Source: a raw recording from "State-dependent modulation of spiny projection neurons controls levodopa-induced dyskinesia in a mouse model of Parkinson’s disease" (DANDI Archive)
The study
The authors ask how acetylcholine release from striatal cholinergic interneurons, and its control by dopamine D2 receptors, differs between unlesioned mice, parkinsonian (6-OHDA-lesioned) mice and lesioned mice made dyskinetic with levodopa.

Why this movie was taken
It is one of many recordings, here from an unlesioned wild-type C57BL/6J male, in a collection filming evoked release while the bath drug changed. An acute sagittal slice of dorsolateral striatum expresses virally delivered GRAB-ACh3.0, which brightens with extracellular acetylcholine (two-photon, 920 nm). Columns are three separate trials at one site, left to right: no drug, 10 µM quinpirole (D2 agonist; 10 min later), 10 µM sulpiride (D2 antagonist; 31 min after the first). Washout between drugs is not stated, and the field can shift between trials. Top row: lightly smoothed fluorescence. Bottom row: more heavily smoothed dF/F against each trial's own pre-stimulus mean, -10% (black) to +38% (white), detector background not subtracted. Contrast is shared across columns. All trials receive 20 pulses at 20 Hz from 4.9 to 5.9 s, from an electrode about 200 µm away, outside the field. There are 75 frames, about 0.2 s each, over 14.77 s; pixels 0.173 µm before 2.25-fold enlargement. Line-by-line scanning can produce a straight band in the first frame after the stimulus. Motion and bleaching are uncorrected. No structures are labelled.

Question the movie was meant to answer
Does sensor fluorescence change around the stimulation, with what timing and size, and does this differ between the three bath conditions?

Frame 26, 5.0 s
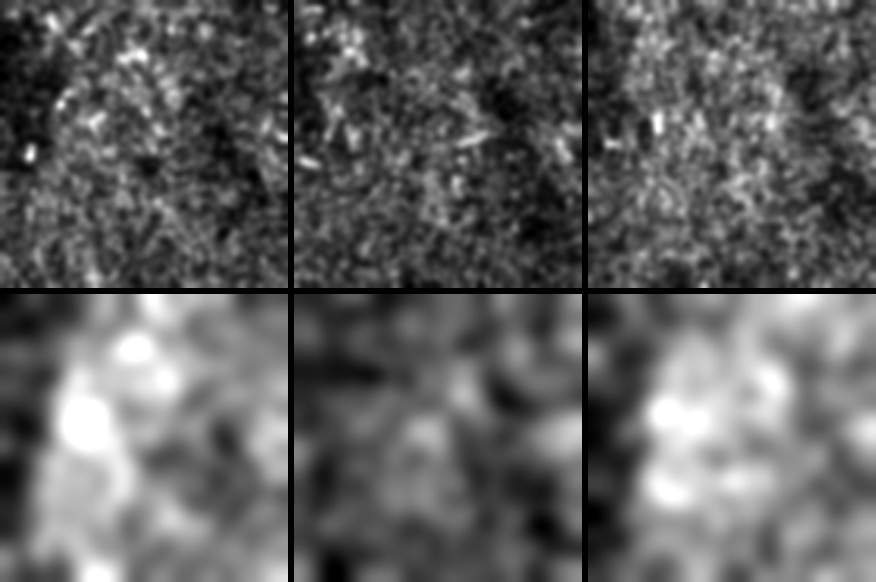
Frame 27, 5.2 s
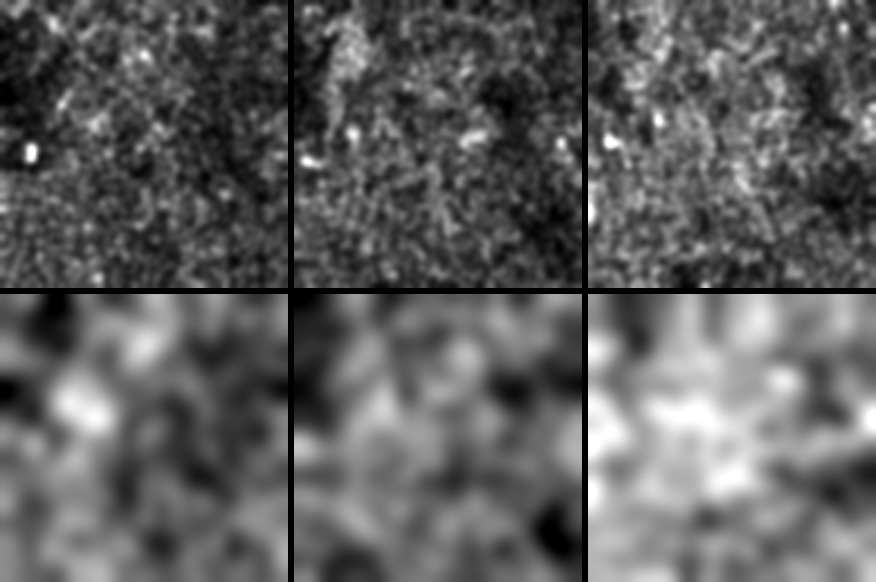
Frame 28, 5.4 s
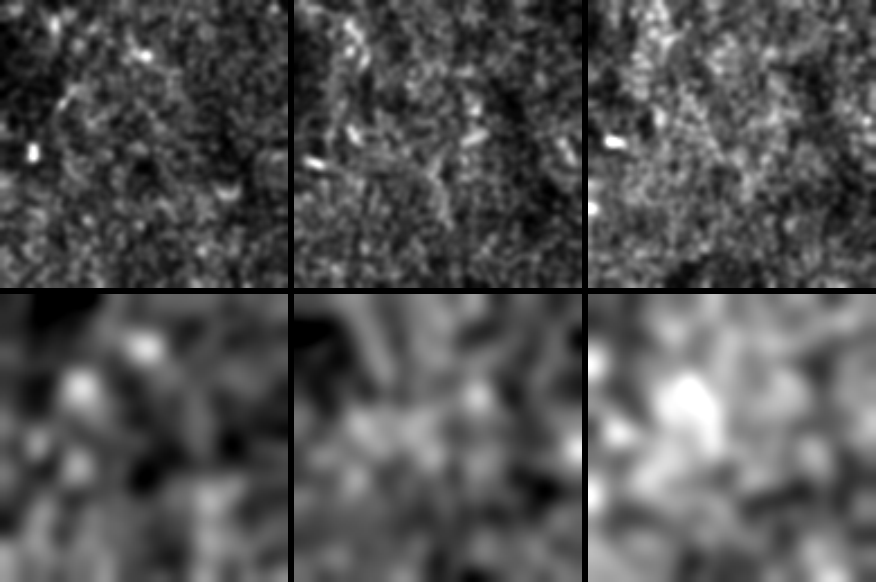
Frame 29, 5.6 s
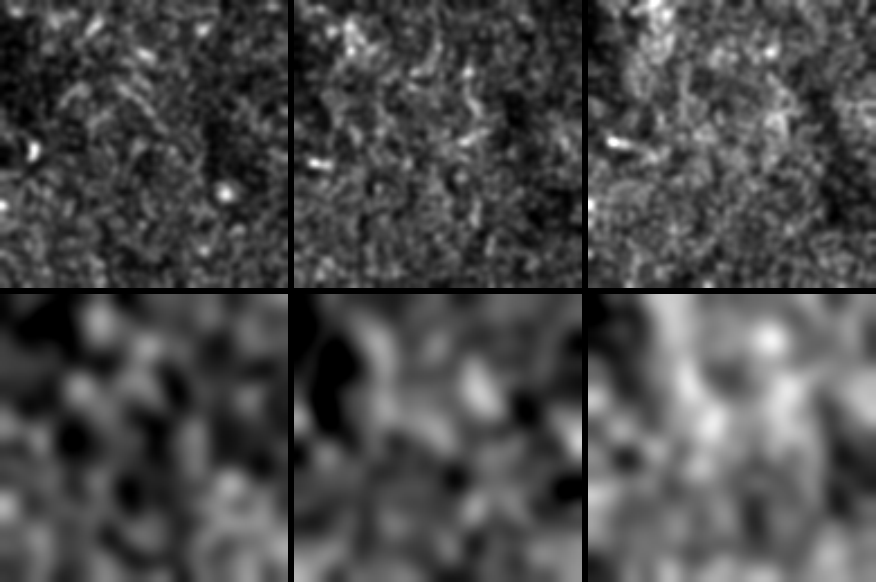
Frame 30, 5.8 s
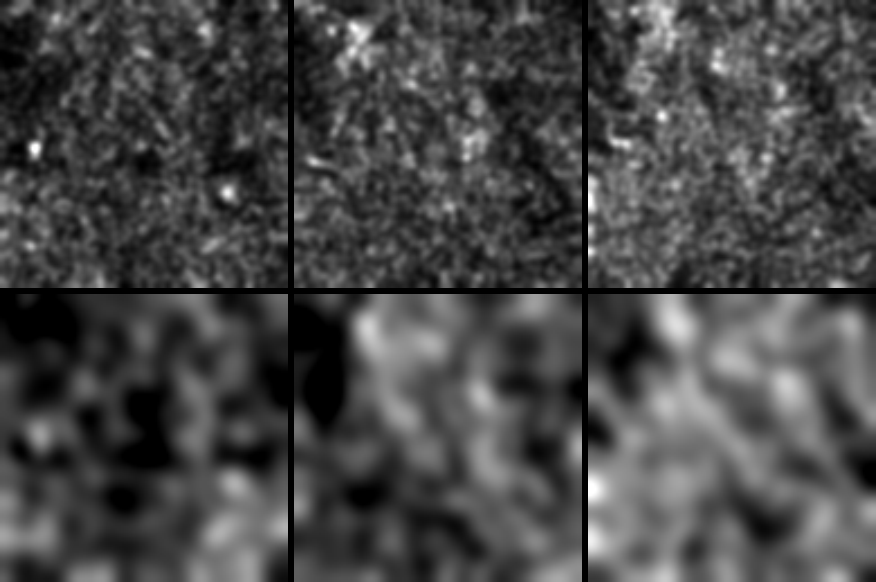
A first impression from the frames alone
D2 blockade prolongs evoked acetylcholine without enlarging its opening burst. Seen: at 5.0 s the no-drug and sulpiride responses are about equal (16-17% mean dF/F). By 5.2 s no-drug has halved to about 9% while sulpiride holds near 19%, and by 5.8 s they are about 1% and 10%. Established: D2 receptors on cholinergic interneurons restrain release, and a G-protein brake needs time after dopamine is released. Inference: endogenous dopamine recruits the brake about 0.1-0.3 s into the train, so blocking it changes duration rather than onset. A ceiling set by sensor or vesicle supply could also hide a larger onset. Drug order and unstated washout confound the comparison.

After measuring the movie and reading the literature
Blocking D2 receptors prolongs burst-evoked acetylcholine signals
In two of two burst-stimulated recordings from unlesioned mice, but none of three from dopamine-lesioned mice, blocking dopamine D2 receptors made the acetylcholine signal last longer while its first fifth of a second stayed the same size; whether that start is truly unchanged or merely hidden by the sensor's limit is untested.

The deciding tests cannot be run from these movies: sensor saturation, dopamine itself, pulse number at one site, and sulpiride without prior quinpirole. And one available result goes against half of the claim: in the single unlesioned single-pulse movie (1 of 1), sulpiride enlarges the opening from 2.8 to 10.6%.

What is seen is solid. Striatal cholinergic interneurons carry D2 receptors that restrain release (established). With a 20 Hz train and no drug, fluorescence rises 16.7% and falls to 9.1, 4.3, 2.5 and 0.9%; with sulpiride it is 16.5, 19.1, 15.2, 12.2 and 10.2%. The first frame differs by -0.5 SD and the next four by 8.5-9.8 SD. This holds in 2 of 2 unlesioned burst movies, from two subjects, the second with no detectable motion. In 3 of 3 lesioned or dyskinetic burst movies, filmed in the same drug order, the sulpiride trace is the no-drug trace times 1.05, 1.05 and 0.87. Small first-frame differences remain there, in both directions. The contrast points to dopamine rather than bath time, without excluding a dopamine-dependent rebound from quinpirole.

How dopamine acts is untested. If the brake stood before the stimulus, as the paper's "basal dopaminergic tone" says, sulpiride should enlarge the opening too, as with the single pulse; a sensor near its limit could hide this in bursts. One gain of 9 with a 30% ceiling reproduces the second unlesioned sulpiride trace (chi-square 3.6 for 8 points), but not the main one (41, or 43 in stable blocks).

Quinpirole gives a further test. In both unlesioned burst movies it cuts the opening about threefold yet leaves later frames near or above no-drug. No constant gain, with any ceiling, fits this (chi-square 71 and 72), whereas constant gain fits quinpirole in all three lesioned movies (5.3, 4.5, 9.4), two of them noisier. Late no-drug release thus looks already braked, as expected if the train's own dopamine recruits D2 receptors. I put this at about 42% and the standing brake behind a compressive sensor at about 38%; both may act.

Each condition is one trial at 0.2 s per frame, whereas the paper averaged two. Frame averaging could hide a brief onset difference; smoothing and dF/F could not create the prolongation.

The nearest paper is the source, PMC12674127, which already reports the larger area and its absence after 6-OHDA. PMC9363114 shows D2 shaping duration rather than amplitude of acetylcholine dips in vivo. What remains new is the split between opening and duration in two burst recordings, which unseen figures of the source may already plot.

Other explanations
Form B, about 38%: a standing D2 brake present before the stimulus, with the larger opening under sulpiride hidden by the sensor's compressive response. For: single-pulse opening 2.8 to 10.6%; in rec_16137357 one gain of about 9 with a 30% ceiling reproduces sulpiride (chi-square 3.6, stable blocks 4.2); in the first frame the 8 weakest no-drug blocks gain (10.6 to 16.9, 18.5 to 25.5) and the 8 strongest do not, though regression to the mean also predicts this. Against: the main movie fits badly (chi-square 41, stable blocks 43); the quinpirole shapes are not a constant gain; single blocks reach 36-40%, above the fitted mean ceiling. Fmax is unavailable.

Drug order, rebound from quinpirole or time, about 11%. For: sulpiride was always last. Against: same order at 32-65 min gives sulpiride gains of 1.05, 1.05 and 0.87 with unchanged shape in lesioned movies. No time-matched unlesioned control exists here, and a dopamine-dependent rebound is not excluded.

Focus change or trial variation, about 6%. For: main no-drug trial moves; single trials. Against: rec_16137357 is still (correlation 0.98, shift 0.0 µm) and shows the larger effect.

Display or scan artefact, about 3%. Against: top and bottom rows agree.

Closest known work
Nearest: PMC12674127 (opened; source, same recordings). Same: larger area with sulpiride in controls, none after 6-OHDA. Left as new: the area gain in 2 of 2 burst movies comes after an unchanged first frame, and quinpirole spares later frames.

PMC9363114 (opened): in vivo GACh3.0; D2 block or deletion from cholinergic interneurons changes duration and rebound of the acetylcholine dip, not its amplitude. Same motif; differs in being a cue-evoked dip in vivo.

PMC10511323 (opened): dopamine inhibits acetylcholine transients through D2 in vivo, and cholinergic firing in slices unless D2 is deleted. Same pathway, different measurement.

PMC13449880 (opened): slice GRAB-ACh3.0; an acetylcholinesterase-inhibiting ligand leaves the single-pulse peak unchanged but triples area. Same signature, different cause.

PMC11578179 and PMC8878708 (opened at keyword passages): nothing matching found. PMC12187130 (abstract opening only, not opened): D2 promotes the pause after a thalamic burst.

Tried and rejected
- Clipping or display scaling: rows agree. Baseline mismatch: absolute rises 59 and 62.
- Processing of the raw data: smoothing is spatial only and each trial has its own baseline, so neither can prolong one trial. Unsubtracted background shrinks dF/F without changing shape. The 0.2 s scan does blur the opening and mixes pre-onset pixels into frame 26, so a brief onset difference could be averaged away. The paper averaged two trials per condition; the movie shows one, so choice of trial could matter.
- Sub-frame dating of the divergence: onset estimates scatter by tens of ms; not usable. In rec_16137357 the earliest band of the first frame differs by +8.8 (SD 2.1), probably onset jitter, but it speaks against strict equality there; the lesioned movies show first-band differences of +7.3, +7.5 and -10.3.
- Against "no sulpiride effect after lesion" as a strict null: first-frame z of 2.7 in rec_16137397, and z of -4.1 to -2.7 over four frames in rec_16137359 (smaller with sulpiride).
- Constant gain without a ceiling for unlesioned sulpiride: chi-square 215 and 309.
- Single-pulse sulpiride from no-drug: gain 2.2 still leaves chi-square 53; the weak no-drug trace makes this uninformative.
- Not runnable here: sensor saturation, dopamine measurement, pulse-number series at one site, sulpiride without prior quinpirole.
- Checks failed as scripts.

